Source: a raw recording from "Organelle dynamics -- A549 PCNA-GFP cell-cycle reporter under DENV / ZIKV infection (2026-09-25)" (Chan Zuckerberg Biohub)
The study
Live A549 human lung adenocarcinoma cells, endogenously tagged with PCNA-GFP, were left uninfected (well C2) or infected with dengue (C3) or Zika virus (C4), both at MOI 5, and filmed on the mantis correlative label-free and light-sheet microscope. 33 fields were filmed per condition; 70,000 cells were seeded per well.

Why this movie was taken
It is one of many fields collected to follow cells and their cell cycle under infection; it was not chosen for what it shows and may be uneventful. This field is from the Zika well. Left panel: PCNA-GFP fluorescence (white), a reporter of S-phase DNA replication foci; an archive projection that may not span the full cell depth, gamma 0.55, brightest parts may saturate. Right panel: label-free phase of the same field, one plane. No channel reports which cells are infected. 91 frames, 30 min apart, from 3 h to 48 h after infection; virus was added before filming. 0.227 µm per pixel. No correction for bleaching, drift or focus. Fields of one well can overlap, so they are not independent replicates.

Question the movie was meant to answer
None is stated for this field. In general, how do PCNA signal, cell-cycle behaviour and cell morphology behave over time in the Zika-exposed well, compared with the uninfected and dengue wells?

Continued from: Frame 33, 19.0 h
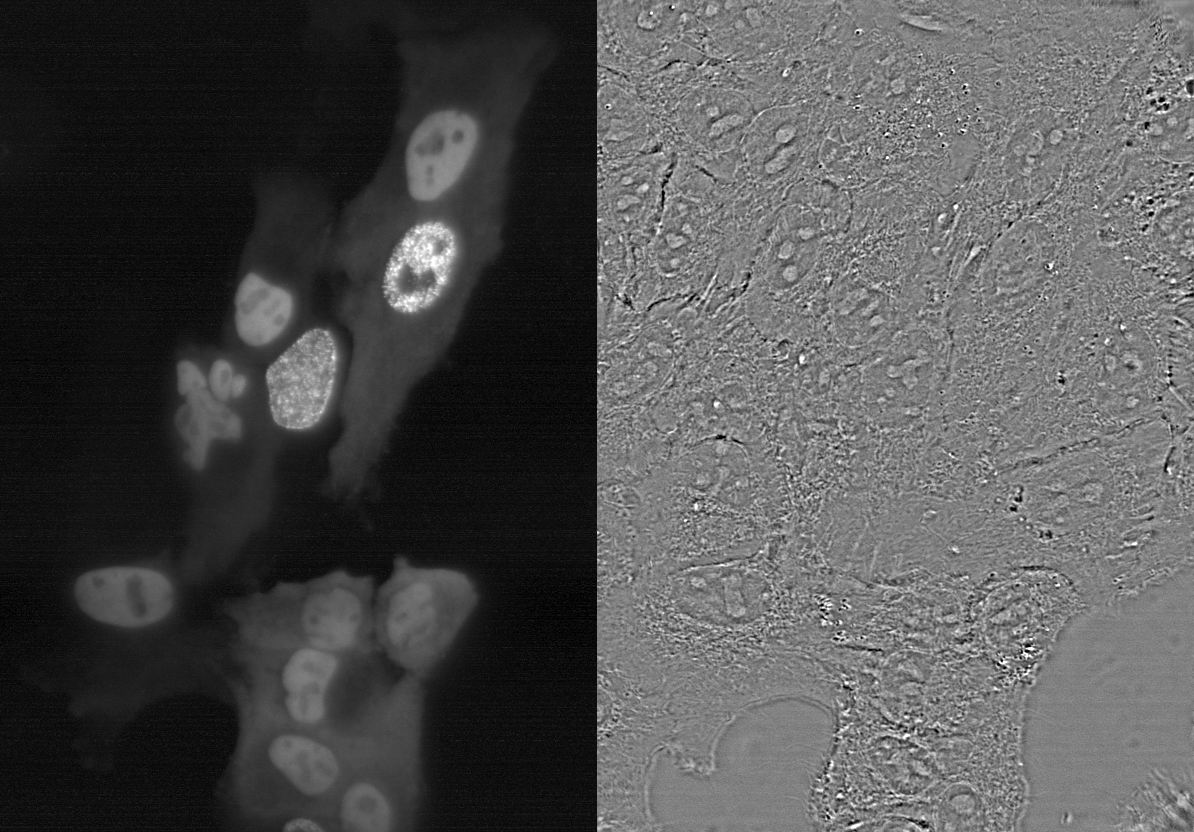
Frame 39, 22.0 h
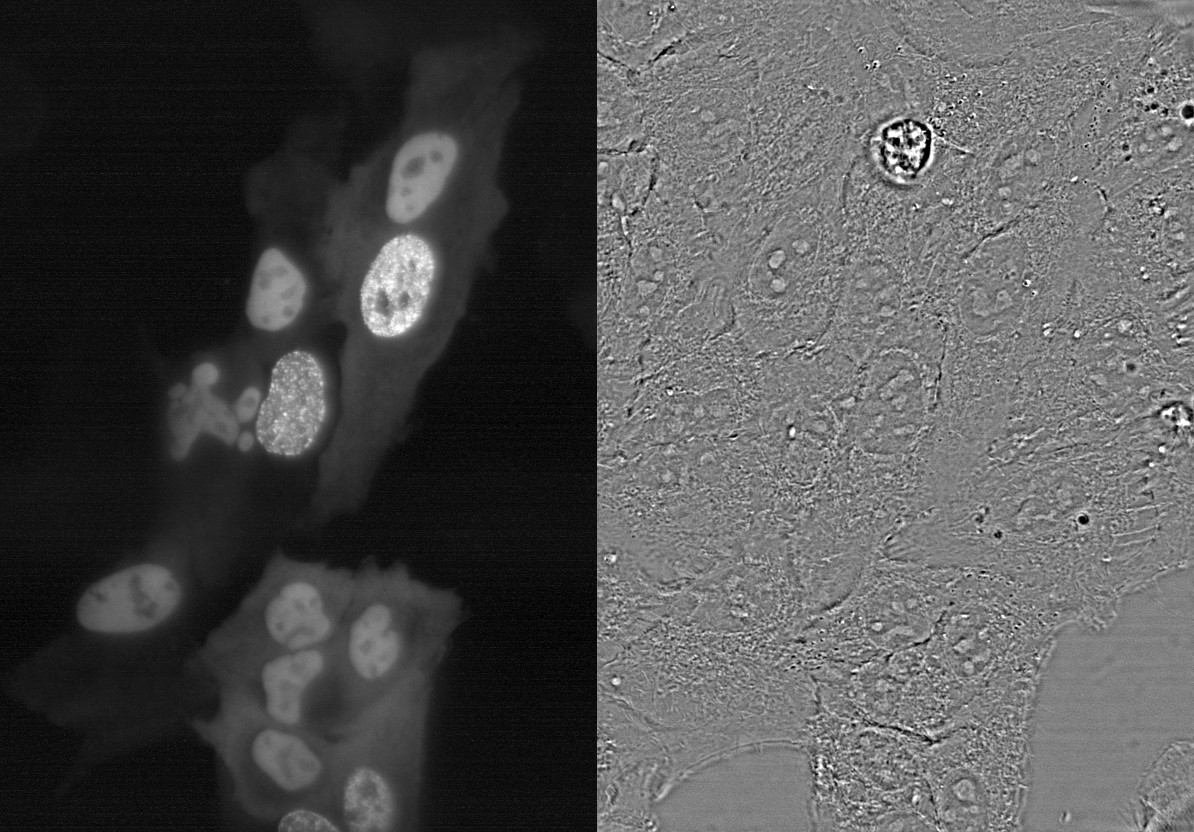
Two untagged cells probably die by apoptosis, while PCNA-tagged neighbours keep replicating. One in the upper island turns from flat to a cluster of blebs between 19 and 19.5 h, then contracts into a compact, refractile body by 21 to 22 h. Another at the right-hand edge follows a similar course. This fits caspase-driven, actomyosin-powered blebbing and shrinkage. Unlike the blebbing division at 5.5 h, neither cell respreads. Zika could contribute, but nothing marks these cells as infected.

The edge-side daughter's lobed nucleus breaks up further, and its buds become apparently separate, PCNA-retaining bodies, though thin bridges may persist. Its PCNA stays diffuse, so it shows no sign of replication. Mechanical or lamina failure remains possible; apoptotic fragmentation is less likely because the process is slow and the cell does not bleb.

A lower-group nucleus forms foci by 21 h, probably entering S. The two island S-phase nuclei continue replicating, the older now about 12.5 h after its foci appeared. The recent mitotic daughters gradually concentrate PCNA in their nuclei, so their import is slow but not blocked.

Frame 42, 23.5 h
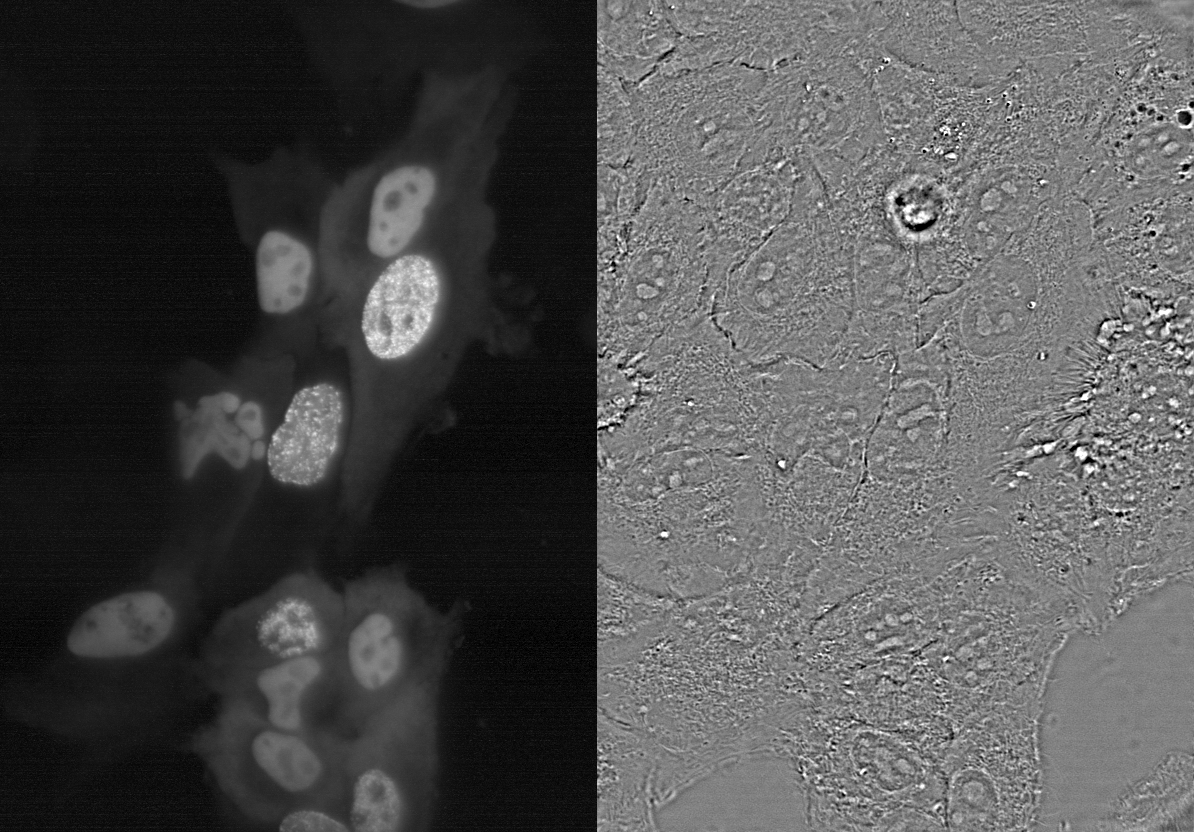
Two neighbouring untagged cells meet opposite fates within half an hour: one divides and the other probably begins to die. The droplet-bearing cell beside the open substrate is flat at 22.5 h and at 23 h is pinched into two lobes by a cleavage furrow, held by retraction fibres. By 23.5 h its daughters are already flattening, so division continues in the Zika well. The cell above it, still flat with clear nucleoli at 23 h, becomes a broad field of refractile blebs on trailing fibres at 23.5 h. This abrupt retraction suggests apoptosis, though cells leaving mitosis also bleb. The faint PCNA-GFP there is continuous with a tagged neighbour's lamella and probably belongs to it. A cell at the opposite edge also blebs; its fate is not yet clear.

The uppermost lower-group nucleus, in one daughter of the division completed by 17 h, probably enters S. It is diffuse at 22 h, gains PCNA foci by 22.5 h, and these brighten and cluster by 23.5 h as clamps load onto DNA. Its G1 therefore lasted only about 5.5 to 6 h; its sister is still diffuse. Both island S-phase nuclei keep replicating.

The fragmented nucleus's bodies shift but retain diffuse PCNA, and one holds a nucleolus-like dark core. Their persistence without cell blebbing still argues against apoptotic fragmentation.

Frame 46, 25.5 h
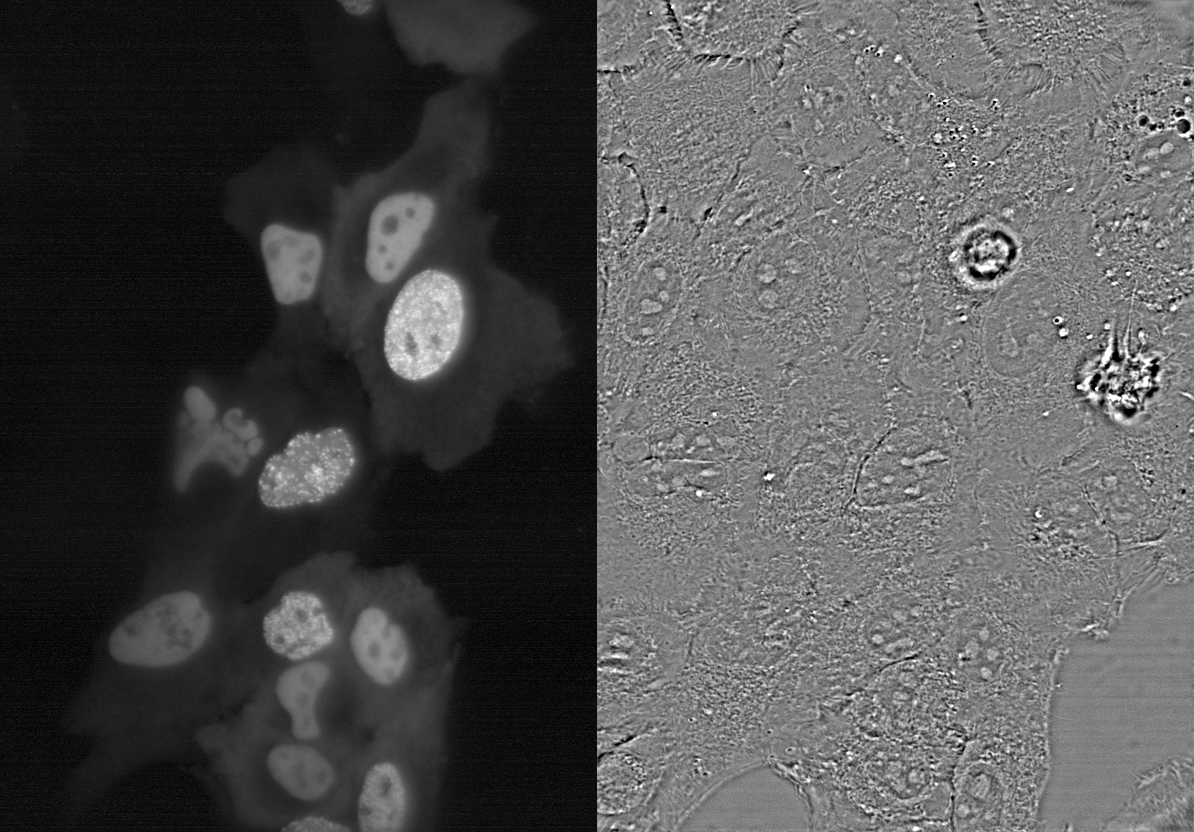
The cell that blebbed at 23.5 h completes apoptotic collapse, while its divided neighbour's daughters settle beside it. The bleb field contracts to a rosette by 24 h, then to a compact, spiky remnant by 25.5 h, and never respreads, making a blebbing division unlikely. The two daughters of the 23 h division lie flat by 24.5 h along a straight shared border. A PCNA-tagged neighbour, whose bright oval nucleus is in S, withdraws its trailing process and spreads a broad lamella beneath or around the remnant. Freed adhesion space probably lets actin-driven protrusion advance, so it migrates while replicating.

A tagged cell at the island's top edge draws in on retraction fibres at 25.5 h with PCNA spread evenly through it, suggesting envelope breakdown and mitosis.

In the nucleus beside the fragmented one, PCNA foci begin to gather into larger, more separated clusters, suggesting progress from mid toward late S. The uppermost lower-group nucleus fills with more evenly distributed small foci and becomes rounder, strengthening the S-entry reading.

The fragmented nucleus keeps remodelling: one lobe elongates and another curls, yet both retain diffuse PCNA, so their envelopes probably remain largely sealed. Zika's contribution to the death or nuclear distortion remains unproven.

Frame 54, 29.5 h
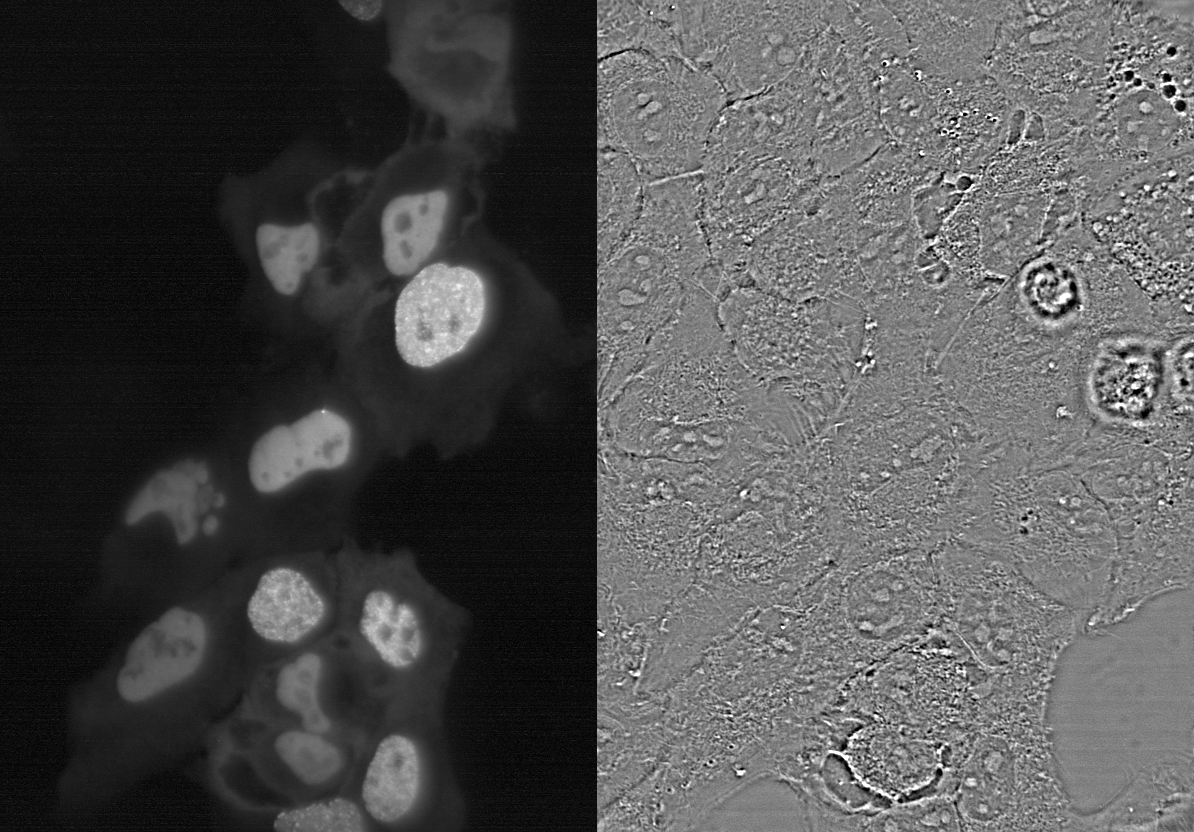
The island cell beside the fragmented nucleus completes replication and enters G2. Its late-S clusters merge into a few very bright ones by 27.5 h, most vanish by 28 h, and PCNA is essentially diffuse by 28.5 h as clamps are unloaded. This is the nucleus whose foci appeared at 9.5 h, so its S phase lasted about 18.5 h, well above the earlier minimum of 11 to 12 h, though replication was not blocked. The large bright nucleus remains in S, but its foci are weakening. The second daughter of the 17 h division enters S at 28.5 h, about 6 h after its sister.

Mitosis also continues. The tagged cell at the top edge blebs at 26 h, respreads by 26.5 h, and regains a PCNA-rich nucleus by 27 h, probably after dividing, though the edge hides part of it. Untagged island cells round up at 26 and 29 h and flatten again.

Large PCNA-excluding compartments open in the cytoplasm of lower-group cells from about 28 h, and between two upper-island nuclei by 29 h, with rounded or crescent-shaped borders in phase. They are probably swelling vacuoles, though gaps between cells are possible. Zika drives ER-derived vacuolation in other cells (PMC6971992), making this a candidate cytopathic effect, but infection is unproven here. The fragmented nucleus still retains PCNA.

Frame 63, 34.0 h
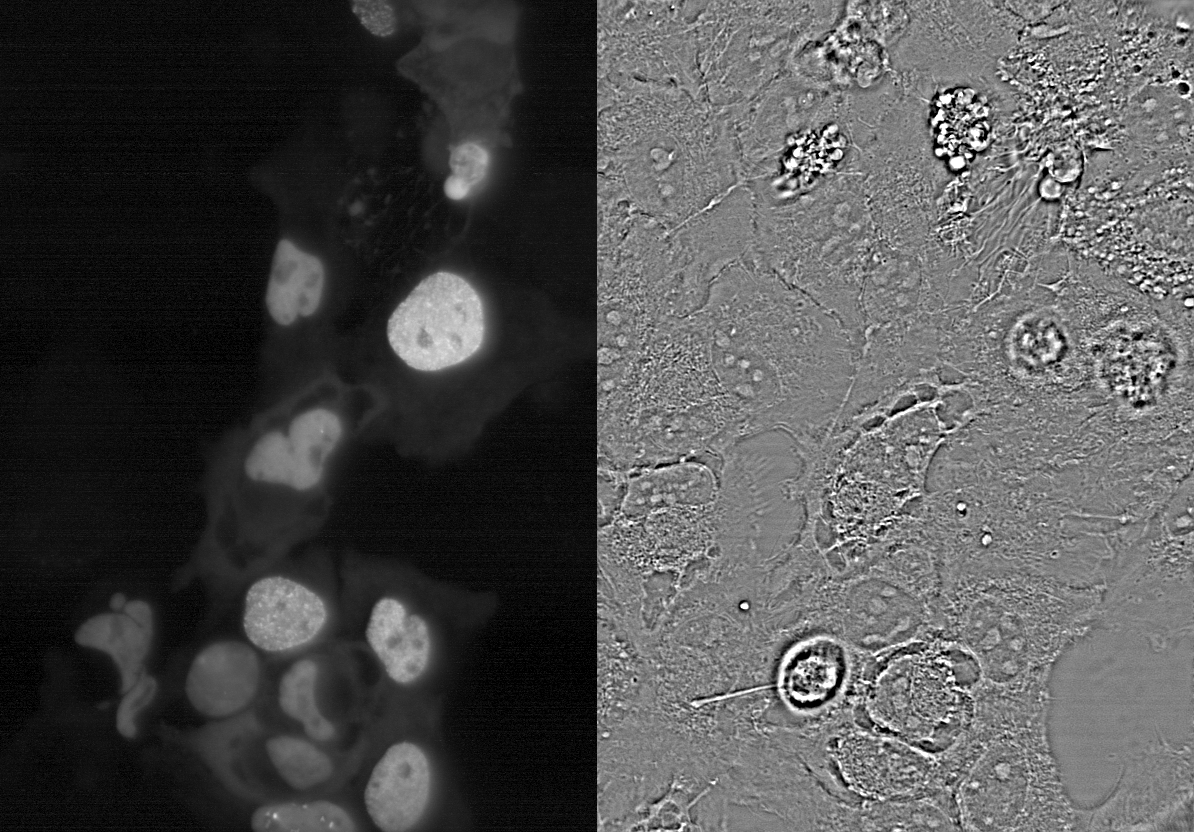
Vacuolation now spreads and, in one PCNA-tagged cell, precedes death. The upper-island cell enlarges its PCNA-excluding compartments through 32.5 h. By 34 h it has collapsed, leaving fibres and debris around a small, bright, budded nucleus, suggesting chromatin condensation. Two untagged island cells bleb by 31.5 and 33 h without such visible vacuoles, so more than one route to death is possible.

The G2 cell forms similar holes around its nucleus by 33 h. PCNA-containing cytoplasm encloses them, favouring vacuoles over gaps between cells. Its nucleus indents, and about 6 h after finishing S it has not divided, against 1 to 2.5 h earlier, so G2 is probably delayed or arrested. Zika-driven ER swelling is a plausible cause, still unproven.

The migrating cell, which had crawled beside the lower group and never showed S-phase foci, retracts at 31 h and blebs at 31.5 h. It then rounds up on a long tail, and by 34 h is a sphere evenly filled with PCNA. This suggests loss of the nuclear envelope, but such a route leaves abnormal mitosis or death open.

The large island nucleus keeps its size, but its PCNA foci have faded to about a third of their contrast at S entry. At the lower edge another nucleus reaches late S, with a few bright clusters. The fragmented nucleus stretches but retains PCNA.

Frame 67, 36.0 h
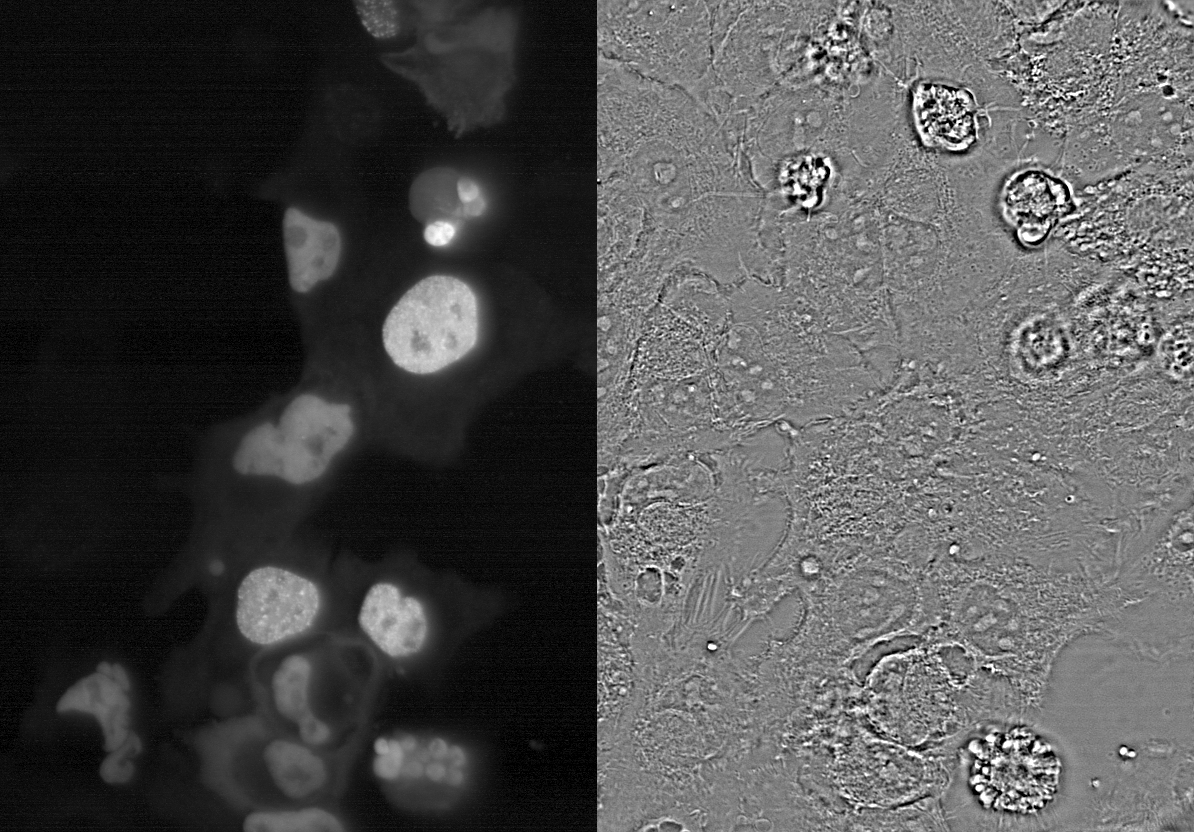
Death spreads to cells without obvious vacuoles, while one vacuolated cell recovers. The rounded migrating cell bursts into blebs at 34.5 h, and by 35 h only small, faint PCNA-containing bodies remain near its site. This resolves the earlier uncertainty in favour of death, although it could have died in mitosis. The lower-group cell beside the open substrate, which entered S at about 21 h and whose fine foci have since faded, is flat with a smooth nucleus at 35 h. It blebs widely with a shrunken nucleus at 35.5 h, and by 36 h is a rosette with PCNA in several round bodies. This speed fits caspase-driven apoptosis. The collapsed upper-island cell compacts around bright, probably condensed nuclear bodies.

The G2 cell's holes shrink from 35 h and are nearly gone by 36 h as PCNA-containing cytoplasm fills in, so its swelling is reversible and need not lead to death. It remains undivided about 8 h after S, strengthening the G2-delay reading. The nucleus at the lower edge loses its last late-S clusters by 35 h and also enters G2.

A lower-group neighbour keeps some crescent-shaped vacuoles, and its nucleus is bent around a round, PCNA-poor but granular region of cytoplasm already present beside it at 19.5 h. Only a fine grain remains in the large island nucleus. Zika's role remains unproven.

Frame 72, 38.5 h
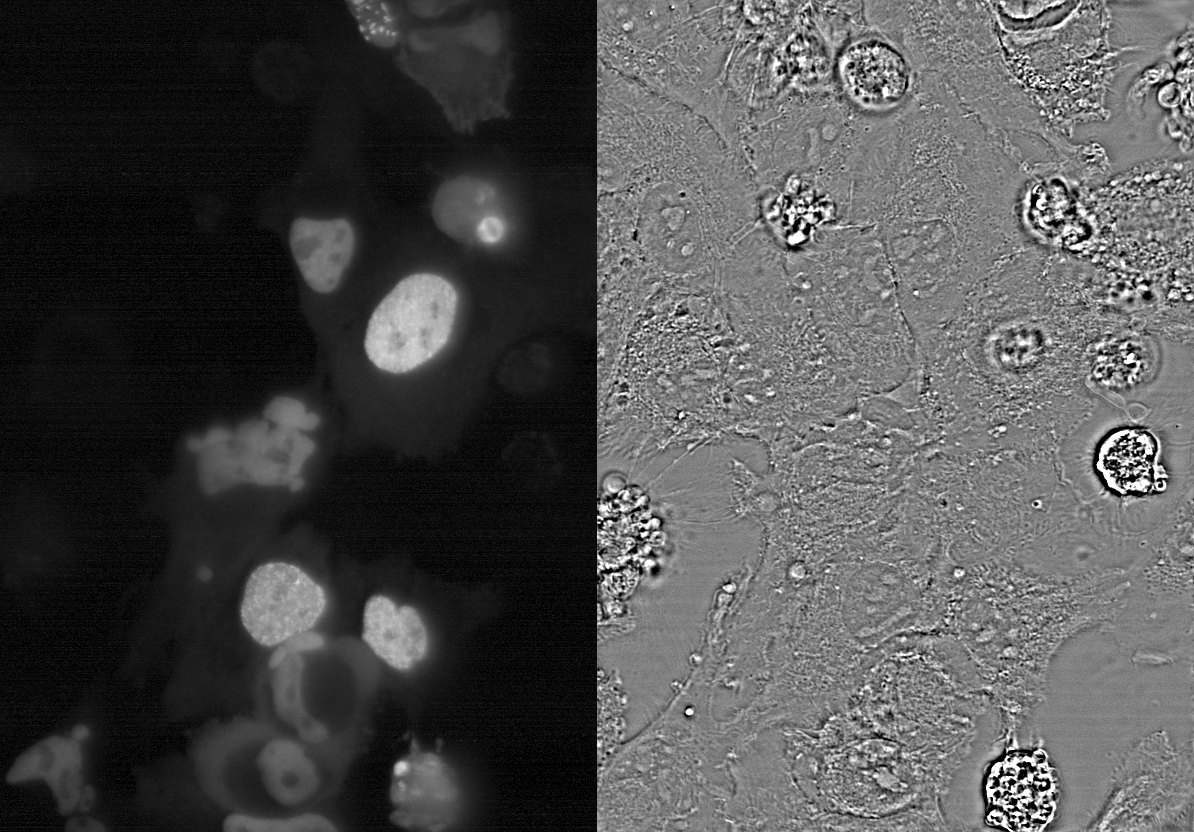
The cell that finished S by about 28.5 h, probably in delayed G2, now deforms its nucleus severely although its vacuoles have receded. A bud emerges by 36.5 h, then more lobes, and by 38.5 h the outline is deeply ragged. PCNA remains mostly nuclear and the cell stays spread, arguing against mitosis or apoptotic fragmentation. Weakened lamina or cytoskeletal pulling is more likely; vacuole recovery did not restore the nucleus.

Apoptosis-like death continues. An untagged right-hand cell blebs by 37 h and rounds into a compact body by 38.5 h, when another starts blebbing at the opposite edge. The tagged rosette also compacts, while the earlier collapsed cell retains a PCNA-rich shell around a dark core, probably condensed nuclear material.

The lower group's crescent-shaped vacuoles have closed by 37.5 h, yet one nucleus stays bent around the round PCNA-poor region and begins to bud. As that region looks granular rather than clear, it is probably organelle-rich cytoplasm; a viral replication compartment is possible but untested. The topmost nucleus still holds small foci, about 16 h after S entry, without the few large clusters of late S. The large island nucleus shows only a faint grain, close to that of nuclei without foci, so whether it still replicates cannot be told. Zika's role remains unproven.

